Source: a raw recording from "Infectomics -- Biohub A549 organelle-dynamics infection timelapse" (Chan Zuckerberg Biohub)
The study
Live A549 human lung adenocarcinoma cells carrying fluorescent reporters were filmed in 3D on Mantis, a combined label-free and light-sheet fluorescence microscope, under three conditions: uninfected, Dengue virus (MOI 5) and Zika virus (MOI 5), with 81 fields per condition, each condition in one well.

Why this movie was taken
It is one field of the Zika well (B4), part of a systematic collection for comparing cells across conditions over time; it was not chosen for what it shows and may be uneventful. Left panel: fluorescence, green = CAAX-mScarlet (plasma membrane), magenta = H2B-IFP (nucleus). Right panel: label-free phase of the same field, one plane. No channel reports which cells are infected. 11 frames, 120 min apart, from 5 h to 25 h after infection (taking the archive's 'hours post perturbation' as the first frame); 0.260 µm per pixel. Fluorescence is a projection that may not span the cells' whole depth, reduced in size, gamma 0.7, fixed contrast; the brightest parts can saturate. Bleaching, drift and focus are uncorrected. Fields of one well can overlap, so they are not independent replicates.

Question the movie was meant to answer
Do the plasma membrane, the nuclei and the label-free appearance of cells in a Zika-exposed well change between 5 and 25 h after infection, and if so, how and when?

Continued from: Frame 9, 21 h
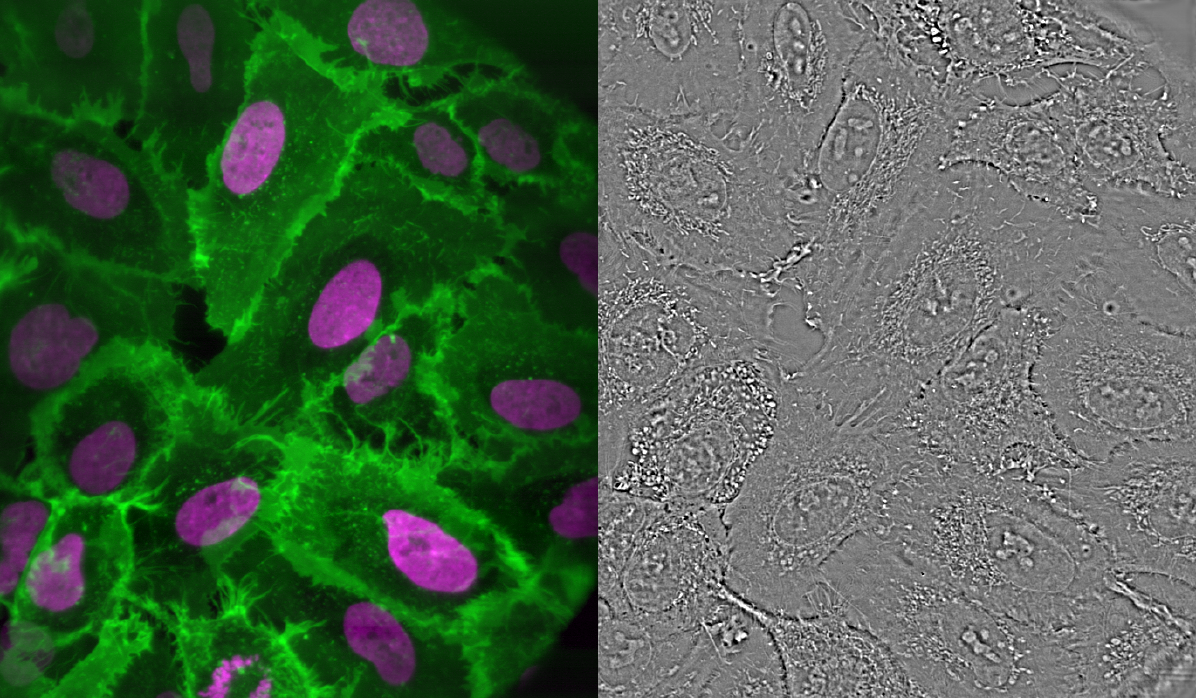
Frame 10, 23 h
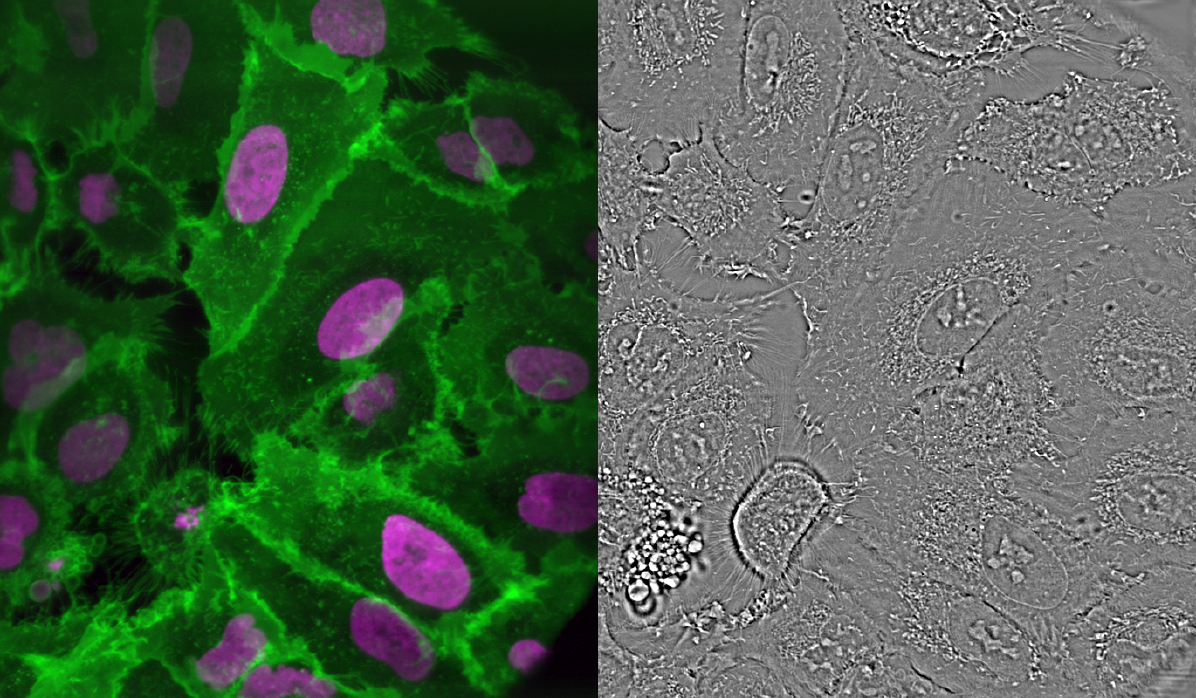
The lower-left cell with the lobed nucleus appears to die, the first probable death in this movie. By 23 h it is a heap of refractile round blebs, some outlined by CAAX, with only small H2B fragments, which fits apoptosis. Virus-induced death is possible, but one dying cell without an infection marker cannot show it.

Division goes on around it. At upper left, the flat cell has just divided: two compact, bar-like H2B masses lie either side of a new CAAX border, crossed by a phase-bright bridge that is probably the midbody. The bright-nucleus cell's neighbour has rounded, with a smooth border and radial retraction fibres. Its H2B forms a small, ring-like clump, probably prometaphase chromosomes seen in part because the projection may miss depth. Death by condensation remains possible.

At the lower edge, the cell with ring-like H2B at 21 h has given way to two nuclei parted by a CAAX border, supporting mitosis. Both are knobbly, with small H2B bodies at their edges, as if chromosomes rejoined the reforming nuclei unevenly.

Gaps have reopened as cells rounded and contracted. The vesicle-rich cell has respread, its refractile bodies less conspicuous. The upper-right daughters' nuclei now press together, but a CAAX membrane runs between them, so they remain two cells.

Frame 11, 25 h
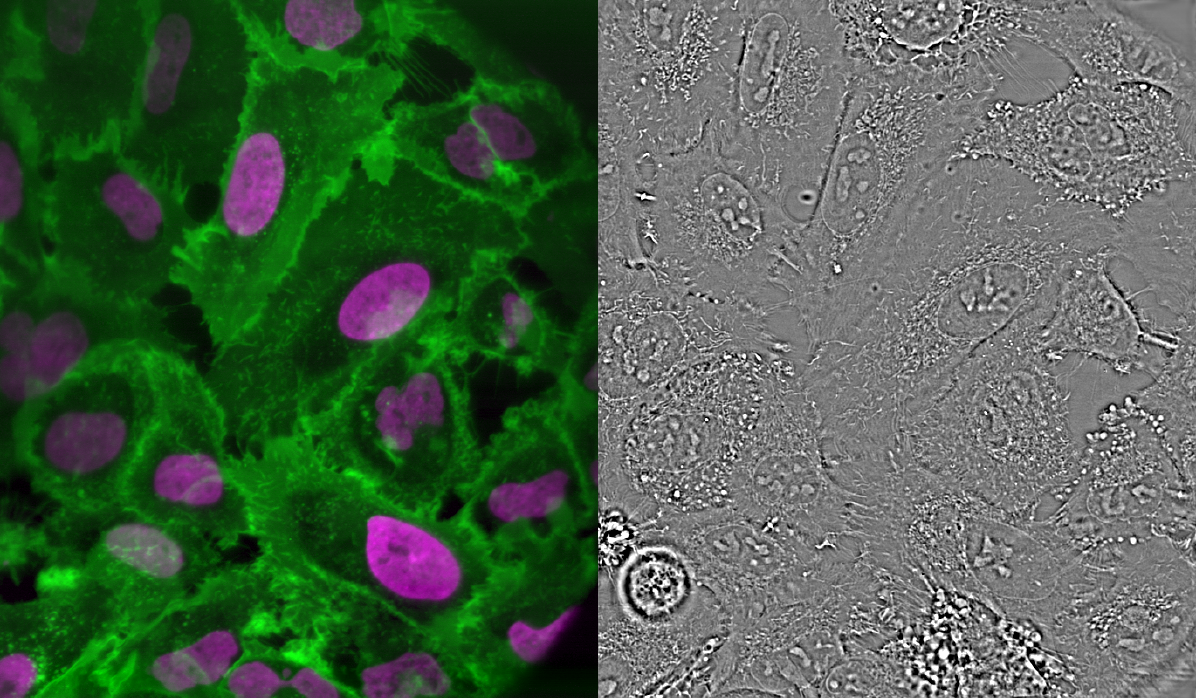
The rounded cell beside the bright-nucleus cell appears to have completed mitosis. By 25 h two flat neighbours occupy its place, each with an oval nucleus, spread H2B and visible nucleoli, so death by condensation at 23 h is unlikely. The upper-left daughters have flattened too, still joined by their phase-bright bridge. On the right, a cell that was flat with a large oval nucleus at 23 h has probably also divided: its place holds a small cell with a much smaller nucleus, tethered by a similar bridge toward another nucleus at the field's edge. A new gap opens beside it, while the left-hand gaps have largely closed.

At the lower edge, one recent daughter's nucleus is now two lobes joined by a thin H2B strand with a detached body nearby, which suggests imperfect segregation or strong nuclear constriction.

The blebbed cell is reduced to refractile remnants without clear H2B, strengthening the case for death. Further right, coarse refractile bodies now cover a lower cell that was clear at 23 h; its CAAX is patchy but its nucleus persists, so this may be early damage or overlying debris. A right-hand cell also carries refractile beads. The central compact cell's nucleus is deeply multilobed, and the vesicle-rich cell's bodies are conspicuous again.

Refractile material has thus increased late, while division and spreading persist. Without an infection marker, none of this can be assigned to Zika.

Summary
These A549 cells behave as a motile epithelium: protrusions spread them, adhesions hold them, and contraction pulls them back. At 5 h they lay flat around about 2,700 µm² of open gap. Lamellae cut this to about 860 µm² by 11 h and 170 µm² by 13 h, with least open space (about 55 µm²) at 17 h. Neighbours crawled over one another's margins, and gaps then reopened locally, reaching about 270 µm² at 25 h. Most nuclei stayed in interphase, and several indented and smoothed again as cells moved.

Division ran through the second half. An upper-edge cell was in mitosis at 13 h and had divided by 15 h; an upper-right cell divided at 17–19 h, upper-left and lower-edge cells at 21–23 h, the bright-nucleus cell's neighbour at 23–25 h, and probably a right-hand cell at 23–25 h. One lower-left cell blebbed and lost most H2B at 23 h, probably by apoptosis. Refractile bodies increased late in some cells.

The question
The movie answers partly. Membrane and nuclear shape change mostly reversibly, and cells still divide and spread. The clearest lasting change is label-free: strongly bright material in phase covers 0.6–0.7% of the field through 13 h, 0.9% at 21 h and 1.9% at 25 h. Besides the dying cell, it includes coarse bodies that built up in one upper-right cell from about 11 h, and a mass and beads on two further cells at 25 h.

Two other fields of the Zika well show the same late rise (0.5–0.8% at 5 h to 1.7–2.3% at 25 h, all three fields), with blebbing cells and fragmented H2B from 19–21 h. Three uninfected fields end at 0.5–1.1%, starting from 0.4–0.7%, and show no clear blebbing death. Motility, division and gap closure occur there too. That fits an early Zika effect; elsewhere, the electrical impedance of Zika-infected A549 layers starts to fall about 24 h after infection (PMC9431523). But each condition is one well, fields may overlap, confluence differs and infected cells are unmarked, so virus cannot be separated from well differences, nor any single change here assigned to it.

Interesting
1. The central compact cell's nucleus is lobed at 5 h, round at 11 h, lobed at 15 h, oval at 21 h and multilobed at 25 h. The changes are clear, the cause is not; cytoskeletal forces or a weak lamina are possible. Faster 3D imaging with actin and lamin reporters, plus myosin inhibition, would test this.

2. One lower-edge daughter has a knobbly nucleus at 23 h and two lobes joined by an H2B strand at 25 h. Imperfect segregation is my guess. An uninfected field also holds two nuclei joined by a long H2B strand, so this needs no virus. Faster chromosome imaging and counts of bridges and micronuclei per division, in infected and uninfected wells, would tell.

3. Refractile bodies behave in two ways: one cell carries a heavy load from 5 h through repeated spreading and contraction, while the upper-right cell gains its load during the movie. Lipid droplets, lysosomes or vacuoles are candidates. Lipid and lysosome dyes, then Zika E or dsRNA staining in both wells, would show whether the gain tracks infection.

